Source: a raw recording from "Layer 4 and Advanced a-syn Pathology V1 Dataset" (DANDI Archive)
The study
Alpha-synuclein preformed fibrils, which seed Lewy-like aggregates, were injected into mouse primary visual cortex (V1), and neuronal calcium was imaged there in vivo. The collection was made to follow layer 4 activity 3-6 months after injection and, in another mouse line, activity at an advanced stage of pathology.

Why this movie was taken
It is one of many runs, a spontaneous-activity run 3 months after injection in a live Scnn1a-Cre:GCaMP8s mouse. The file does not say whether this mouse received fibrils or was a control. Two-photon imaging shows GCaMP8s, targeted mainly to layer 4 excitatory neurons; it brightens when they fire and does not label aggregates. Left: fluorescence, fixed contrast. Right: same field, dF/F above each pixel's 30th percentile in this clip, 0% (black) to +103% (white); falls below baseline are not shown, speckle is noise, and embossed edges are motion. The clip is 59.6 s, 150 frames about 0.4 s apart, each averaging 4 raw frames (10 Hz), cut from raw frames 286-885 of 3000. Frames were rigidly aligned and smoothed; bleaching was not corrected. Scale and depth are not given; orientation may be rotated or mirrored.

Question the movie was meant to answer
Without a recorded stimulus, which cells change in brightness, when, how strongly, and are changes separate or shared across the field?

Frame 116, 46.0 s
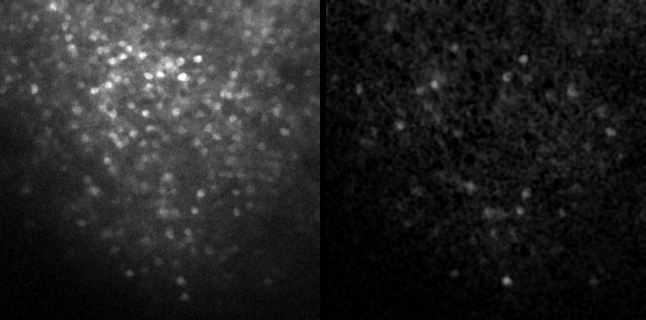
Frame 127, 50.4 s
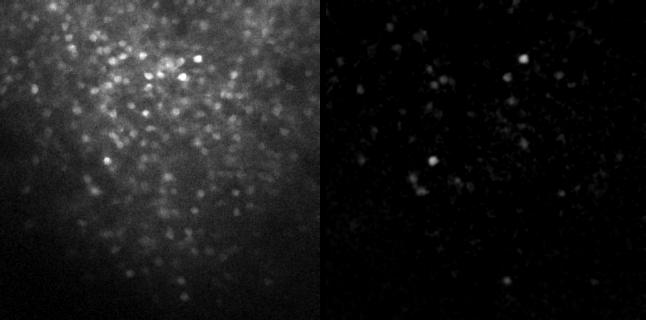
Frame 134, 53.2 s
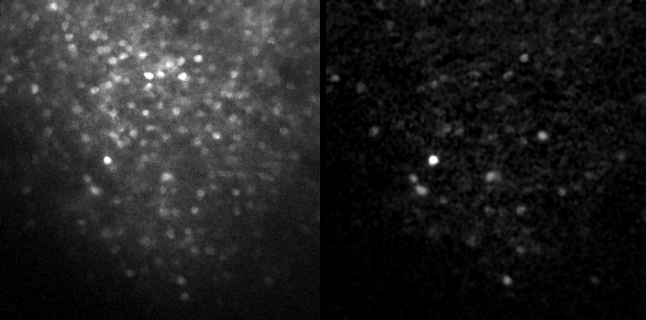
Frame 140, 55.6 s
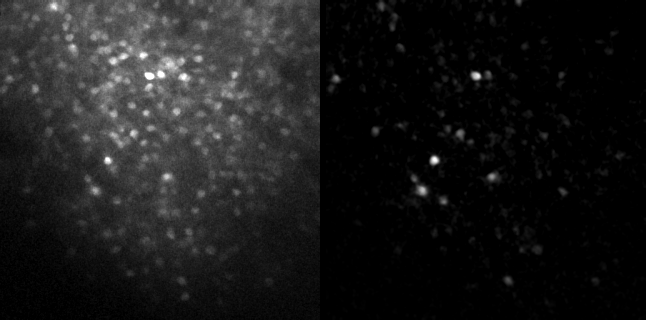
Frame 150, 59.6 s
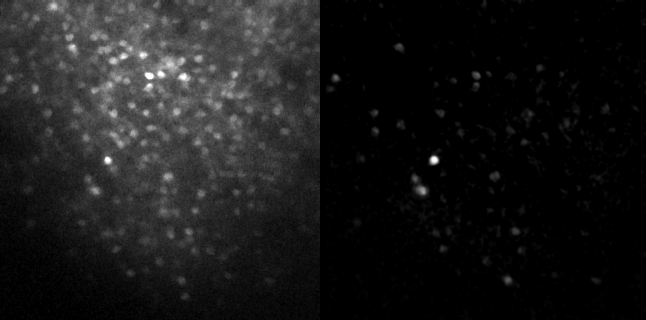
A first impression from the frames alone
A dispersed early set of cells returns together late in the clip. Beyond the side group already noted, a triangle of three bright-cluster somata visible at about 6-12 s reappears at 57.6-59.6 s, and a broad, soft-edged soma site faint at 2.8-4.8 s returns strongly at 53.2-56 s. They are mostly weak or absent between 20 and 45 s, though two of the trio appear briefly around 32-35 s. Inference: re-entry of a distributed ensemble, or the focal plane drifting away and returning. Because the cells are far apart, shared scattered light from one bright soma is an unlikely explanation.

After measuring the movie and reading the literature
A few early-active neurons brighten again later
In this one-minute recording 16 of the 61 visual-cortex cell sites active in the first 18 seconds were bright again in the last 12 seconds, but they came back at different times, most did not come back, and there is no firm evidence that they returned as a group.

Three tests the claim needs could not be run: the full 300 s recording, a depth reference and the animal's behaviour are not available. One minute contains a single departure and a single partial return.

What is seen: layer 4 is busy in the first 18 s, with 61 of 248 sites active at a 20% threshold. Most strongly active ones dim between 12 and 20 s. Five of the seven sites the reader pointed to come back clearly after 46-53 s: the side neuron, two lower companions, the so-called broad soma, which is ordinary in width, and one of the trio. The trio does not return together. Over the field 16 of 61 early sites are active late. Among all 37 strongly dimming early sites the return is graded: median 0.35 of the early level, 12 above one half, 14 below one fifth.

Do they return as a group? The evidence is mixed and mostly negative. Early-late overlap is no greater than in time-shifted traces (22 against 28 expected; early-late-not-mid 15 against 16.4), and pair correlations among ten named sites are not kept. Against my reading, early-late similarity exceeds early-mid more than shifted traces allow (p 0.018), returns after 20 s gaps exceed a shuffle at thresholds of 12-20% but not 25-30%, and four cells rise together near 53 s. The preference of late cells for early-only sites holds at one of five thresholds (p 0.052). No other movie of five repeats it robustly.

Could optics have made it? Scattered light is unlikely, since separate somata with different time courses survive background subtraction. Depth is open. Pixels away from active cells regain about 0.65 of their early pattern, starting near 40 s, when brightness dips. Cells jumping 17-48% within 0.8 s at staggered times beside quiet neighbours argue that much of the return is activity, but a contribution from the plane is likely. Frames average four raw frames, which blurs fast events; the 30th-percentile baseline favours on-off patterns; rigid alignment cannot correct depth; and this excerpt is one fifth of the run. None of these would create the clear single-cell returns, but all could shape the counts.

My inference is separately timed epochs in individual cells over a slow shared change. Recurring spontaneous groups in mouse visual cortex are already reported (PMC8376248). The source paper was not found and the mouse's treatment is unknown, so nothing here bears on fibrils.

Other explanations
1. Focal plane moves away and partly returns: about 25% as the main cause, and a likely contributor. FOR: pixels away from active cells show the same blocks; after contrast, lateral shift and blur are regressed out they regain 0.6-0.7 of the early pattern, starting near 40 s, before most cells return. The early and late difference maps correlate at 0.48 using separate halves of the middle. Brightness dips at about 40 s. The early-mid change is 0.19 of structural contrast, as large as a 1-1.5 px blur. The median return of unselected early sites (0.35) is graded rather than all-or-none. AGAINST: some sites return fully (5/37 above 1) while 14/37 stay below 0.2; abrupt staggered jumps with quiet neighbours; residual lateral shifts only about 0.25 px. Tissue at different depths could give mixed returns, and the inactive pattern could itself be weak activity, so this is not excluded.
2. Re-entry of a coordinated ensemble: about 12%. FOR: gap-return excess at low thresholds, p 0.018 similarity contrast, four cells rising together near 53 s. AGAINST: staggered return; pair correlations among ten named sites are not preserved between blocks (r 0.07); trio absent; the preference of late cells for early-only over mid-only sites, p 0.052 at 20%, is p 0.25-1.0 at the four other thresholds; no repeat in this mouse.
3. Scattered light or neuropil from one bright soma: under 3%. Separate soma-sized sites with different time courses survive local subtraction.
4. Display and processing: clipping shapes the side plateau and the left-panel trio. The 30th-percentile baseline forces any cell to be dark for about a third of the clip. These affect shapes and counts but not the five clear returns.

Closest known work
Nearest: PMC8376248 (opened by keyword passages). Spontaneous ensembles recur in layer 2/3 of awake mouse visual cortex, some over weeks, found by coactivity above circular-shift surrogates in 5-min sessions with running recorded. Same: dispersed V1 cells recurring without a changing stimulus. Differs: layer, session length, behaviour recorded, significance shown. What is left as new here: only that single layer 4 cells do this within one clip, which is not a finding of its own.
PMC5766587 (opened by passages): slow opposing groups, to tens of seconds, in somatosensory slices recorded with electrodes.
PMC5030095 (opened by passages): layer 4 V1 excitatory cells' locomotion responses depend on context; bears on a behavioural cause, does not address recurrence in the passages read.
PMC7318612 (opened by passages): z-motion of several microns occurs in awake V1 imaging; it says somata change relatively little over a few microns. Bears on the depth rival.
PMC8643497 (opened by passages): fibril-seeded mice, raised spontaneous activity in layer 2/3 somatosensory cortex; different area and layer.

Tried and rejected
Circular-shift null as sole test: it joins the clip's end to its start and inflates early-late overlap, so an epoch/gap shuffle was added. Hypergeometric overlap (p 0.002) and Fisher early-late association: mainly reflect never-active sites. Seven hand-picked non-returning against seven returning cells (0.1 against 1.1-1.3): chosen after the fact, replaced by all 37 strong early sites. Single-threshold tests at 20%: replaced by five thresholds, which removed the early-only preference and limited the gap excess to low thresholds. Left-panel trio traces: saturated. Frame-border shift estimate: no usable border. Looser inactive masks: tightened, partial return remained. Not possible here: the full 300 s similarity matrix, a depth stack and behaviour.

